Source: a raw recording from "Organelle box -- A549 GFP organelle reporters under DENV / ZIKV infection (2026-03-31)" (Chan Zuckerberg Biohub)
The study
Live A549 human lung adenocarcinoma cells, each well carrying one GFP-tagged organelle marker, are imaged in 3D every 6 hours on a spinning-disk confocal, in uninfected, dengue-infected and Zika-infected wells.

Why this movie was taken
It is one of 9 fields from the dengue well (C6) with the RAB11A marker, collected alongside Zika (D6) and uninfected (A6, B6) wells so that conditions can be compared; it was not chosen for any event. Left panel: GFP-RAB11A, a marker for recycling endosomes, as a maximum projection that may not span the whole cell depth, reduced in size, gamma 0.7, fixed contrast; the brightest parts can saturate. Right panel: label-free phase of the same field, one plane. 0.352 µm per pixel. Only 4 frames, at 0, 6, 12 and 18 h after the first; filming began a few hours after virus was added, dose not given. No channel reports which cells are infected. Cells can move, divide or detach unseen between frames. Bleaching, drift and focus are uncorrected. Fields of one well may overlap and are not independent replicates.

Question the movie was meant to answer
Do the distribution and brightness of the RAB11A signal, and the cells' shape and number, change over 18 h in a dengue-infected well, and does any change differ from that in the other wells?

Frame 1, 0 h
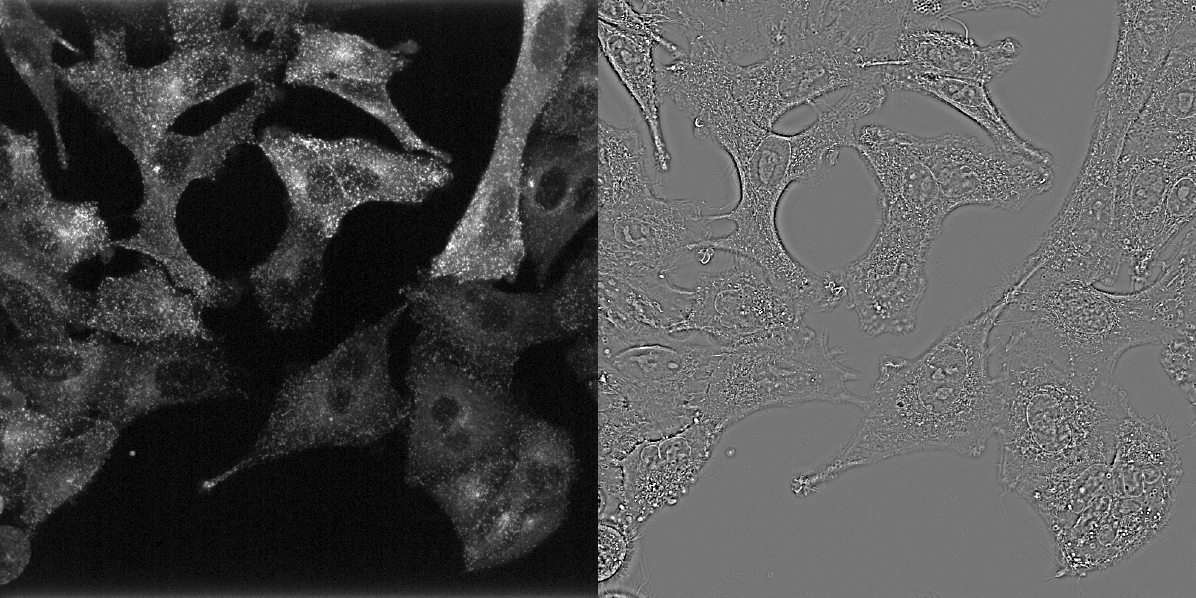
These A549 cells are sorting and returning membrane through RAB11A recycling endosomes. RAB11A is a small GTPase: bound to GTP it sits on vesicles and recruits motor adaptors and tethers that carry receptors and adhesion proteins back to the surface, while its GDP-bound form is held soluble in the cytosol. In other cells the compartment typically gathers near the centrosome, with carriers travelling along microtubules to the periphery.

Here most cells have many fine puncta spread through the cytoplasm over a diffuse haze, probably soluble GFP-RAB11A plus vesicles too small to resolve. Nuclei are largely excluded, several cells show a denser patch beside the nucleus, and puncta also crowd some cell ends, including the tip of a long, thin process, consistent with delivery to or retention at the edge. Brightness differs severalfold between neighbours, which probably reflects expression level and cell thickness, so it cannot identify infected cells.

Dengue enters by endocytosis and replicates on remodelled ER, so infection could disturb recycling indirectly or through virion traffic. A few hours after virus addition, most cells are flat, attached and spread in a patchy layer, with no widespread rounding. This is a starting state, not proof of an uninfected one.

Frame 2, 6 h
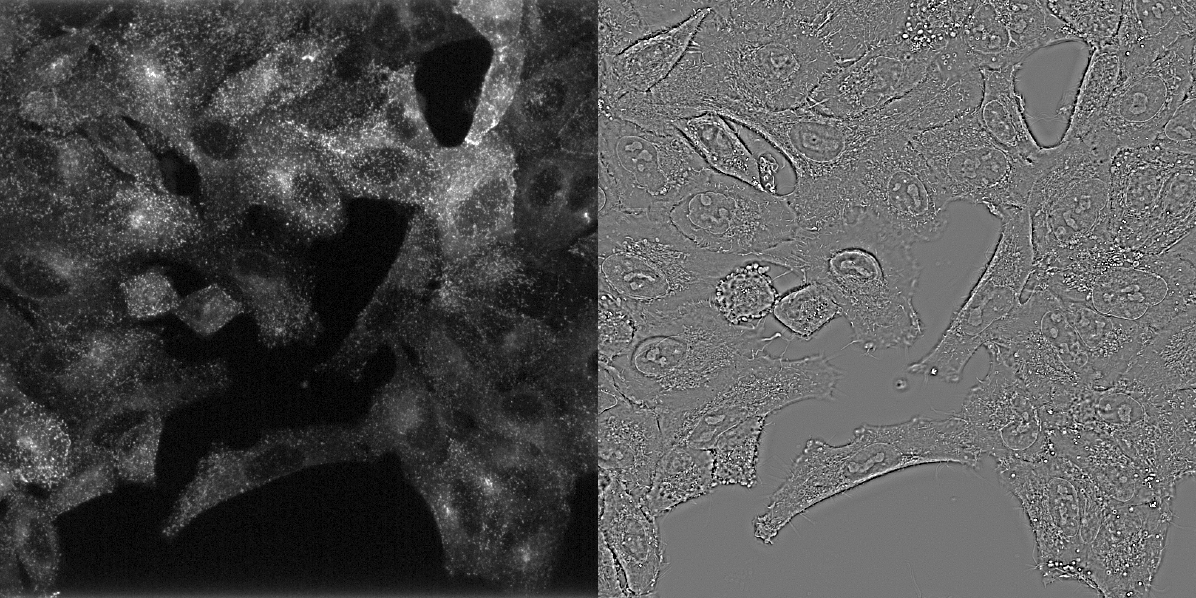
The A549 layer is closing its gaps: cells now cover much of the ground that was bare between them in the upper half, and broad sheets meet where narrow bridges stood. Spreading, migration and division could all contribute, but a 6 h gap prevents tracing most individuals, and entry from outside the field or stage drift is possible. Two small, compact neighbours could be daughters respreading after division, though only one looks coarsely granular in phase, so retraction or stress in that cell is also possible.

RAB11A endosomes remain abundant and punctate. Several cells show a clear juxtanuclear cluster, probably the pericentrosomal recycling compartment, and puncta line up in a band where cells crowd together, possibly supplying membrane or adhesion proteins to a contact, or just overlapping cell margins in projection. Similar clusters existed at 0 h, so this is not clear evidence of redistribution. Without widespread rounding or loss, any dengue effect is not yet apparent here; the uninfected wells are needed for comparison.

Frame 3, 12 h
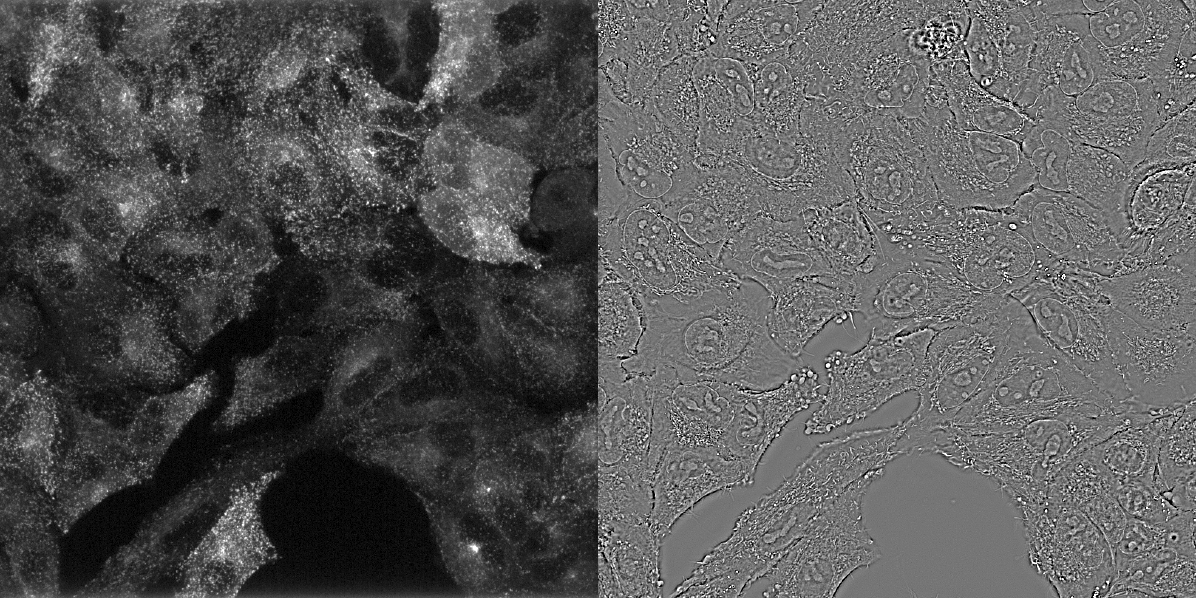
The A549 layer has kept closing, from roughly 87% to 94% of the field. Cells now occupy the upper hole and much of the central gap, leaving a narrow channel and one large bare area bordered by elongated cells. Spreading and migration probably did most of this, with division possible. Some filled areas stay dark for RAB11A although phase shows cells there, so they hold low-expressing or thin cells.

RAB11A recycling endosomes keep both arrangements seen at 6 h. Several central cells carry dense puncta throughout the cytoplasm, while other cells hold juxtanuclear clusters, and a cell beside the large bare area has the sharpest focus so far, about four times the local signal. Clusters stand out from their surroundings as much as before across the field, so the compartment has not dispersed as the cells spread. Two bright adjoining cells have a strong diffuse pool; in one, puncta gather beside the nucleus and toward one end.

The compact pair is no longer recognisable, so respreading after division remains unproven. A refractile, granular clump suggests local stress or death, and one dim, rounded cell may be dividing or detaching. With most cells still spread, neither establishes a dengue effect.

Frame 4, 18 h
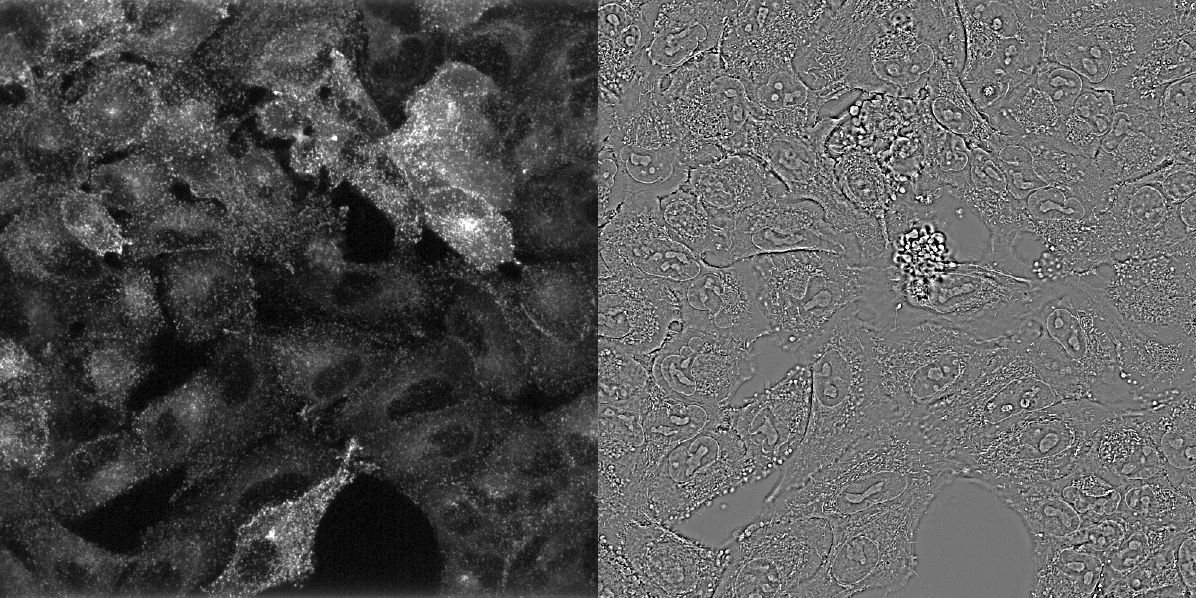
The A549 layer is still sealing gaps while losing cover locally. Neighbouring cells have bridged the narrow channel, leaving two pockets, and the large bare area has shrunk by nearly half. Yet a gap of about 290 µm² has opened among the upper-central cells, where cells covered the ground at 12 h, with a smaller one beside it. It lies next to a cluster of refractile, grape-like blebs. That form suggests apoptosis, with neighbours retracting or a cell detaching, although floating debris could have settled there. Nearby, a coarsely vacuolated body overlaps RAB11A signal containing round dark holes and is partly separated from its neighbours by dark clefts, probably a stressed or dying cell; at 12 h that place held flat cells full of puncta.

RAB11A endosomes persist elsewhere. A bright, compact cell has a strong juxtanuclear focus; it is probably one of the bright pair at 12 h, whose puncta already gathered beside the nucleus. Other cells show softer clusters. Beside the bare area, a bright cell, probably the one there before, has a long process packed with RAB11A puncta along its length, about as bright as the cell body and with no stronger signal at the tip. If it is the same cell, the tip reaches about 30 µm beyond its corner at 12 h, which favours an extending or forward-carried process over a tail left behind.

Dengue could contribute to the damage, but a few abnormal cells without an infection marker cannot show this.

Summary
A549 cells use RAB11A, a small GTPase, to return internalised membrane, receptors and adhesion proteins to the surface. In other cells its vesicles gather near the centrosome and travel along microtubules to the edge. Here puncta filled the cytoplasm throughout, with denser juxtanuclear patches in some cells and enrichment at some cell ends.

At 0 h the cells formed a patchy, well-spread layer over about three quarters of the field. Cover rose to roughly 87% at 6 h, 94% at 12 h and 97% at 18 h. Juxtanuclear RAB11A clusters were present in every frame and stood out from their surroundings equally throughout; the sharpest focus was at 12 h. By 18 h the remaining large gap had shrunk, while a gap of about 290 µm² had opened beside a blebbed, probably apoptotic body and near a coarsely vacuolated one. Spreading, migration and division probably closed the layer, but 6 h intervals leave their shares unknown.

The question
Over 18 h the layer became denser, and visible nuclei roughly doubled by a hand count, though cells entering the field could contribute. Most cells stayed flat and attached; blebbing and vacuolation at 18 h were local. RAB11A remained punctate without a field-wide shift, and mean brightness over marker-positive area stayed within about 5%, while neighbouring cells differed severalfold.

A limited comparison found no dengue-specific change. Three uninfected fields also filled in (about 60 to 90%, 69 to 97% and 53 to 79%), as did a second dengue and one Zika field. Cluster contrast was similar in all, and brightness drifted by less than 10% everywhere. Blebbed or vacuolated bodies appeared in the other dengue and the Zika field, but refractile or granular cells also occurred in uninfected ones, too few to compare rates. Infected cells are unmarked, few fields were compared, and starting density differed. In other work on A549 cells at high dose, a dengue stress response, eIF2α phosphorylation, was detected at 24 h (PMC2045667), so filming may end before strong effects.

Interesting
1. RAB11A was about threefold brighter at the tip of a thin process than along its shaft at 0 h. A process packed with puncta at 18 h showed no such tip excess, and a bright tip also occurs in an uninfected field, so this needs no infection. Carriers may feed membrane or integrins to an extending tip, or accumulate as a tail retracts. The RAB11 partner RCP affects A549 motility and recycles N-cadherin (PMC5739595). Imaging every few seconds to minutes with an integrin label, then depleting RAB11A, would test the role.

2. The vacuolated body at 18 h overlaps RAB11A signal with round dark holes. Swollen endosomes or lysosomes, ER-derived vacuoles or lipid droplets could exclude the marker, in a dying cell or one engulfing a neighbour. The holes are clear, their identity unknown. LAMP1, ER and lipid dyes, with dengue NS3 or envelope staining, would help, compared across wells.

3. Several nuclei contain long, curved nucleoli in phase, already at 6 h and also in an uninfected field. They are probably normal A549 variation, easier to see when the nuclei are flat and in focus; whether infection makes them commoner is untested. Blinded nucleolar shape measurements in all wells, with fibrillarin and viral staining, would test it.

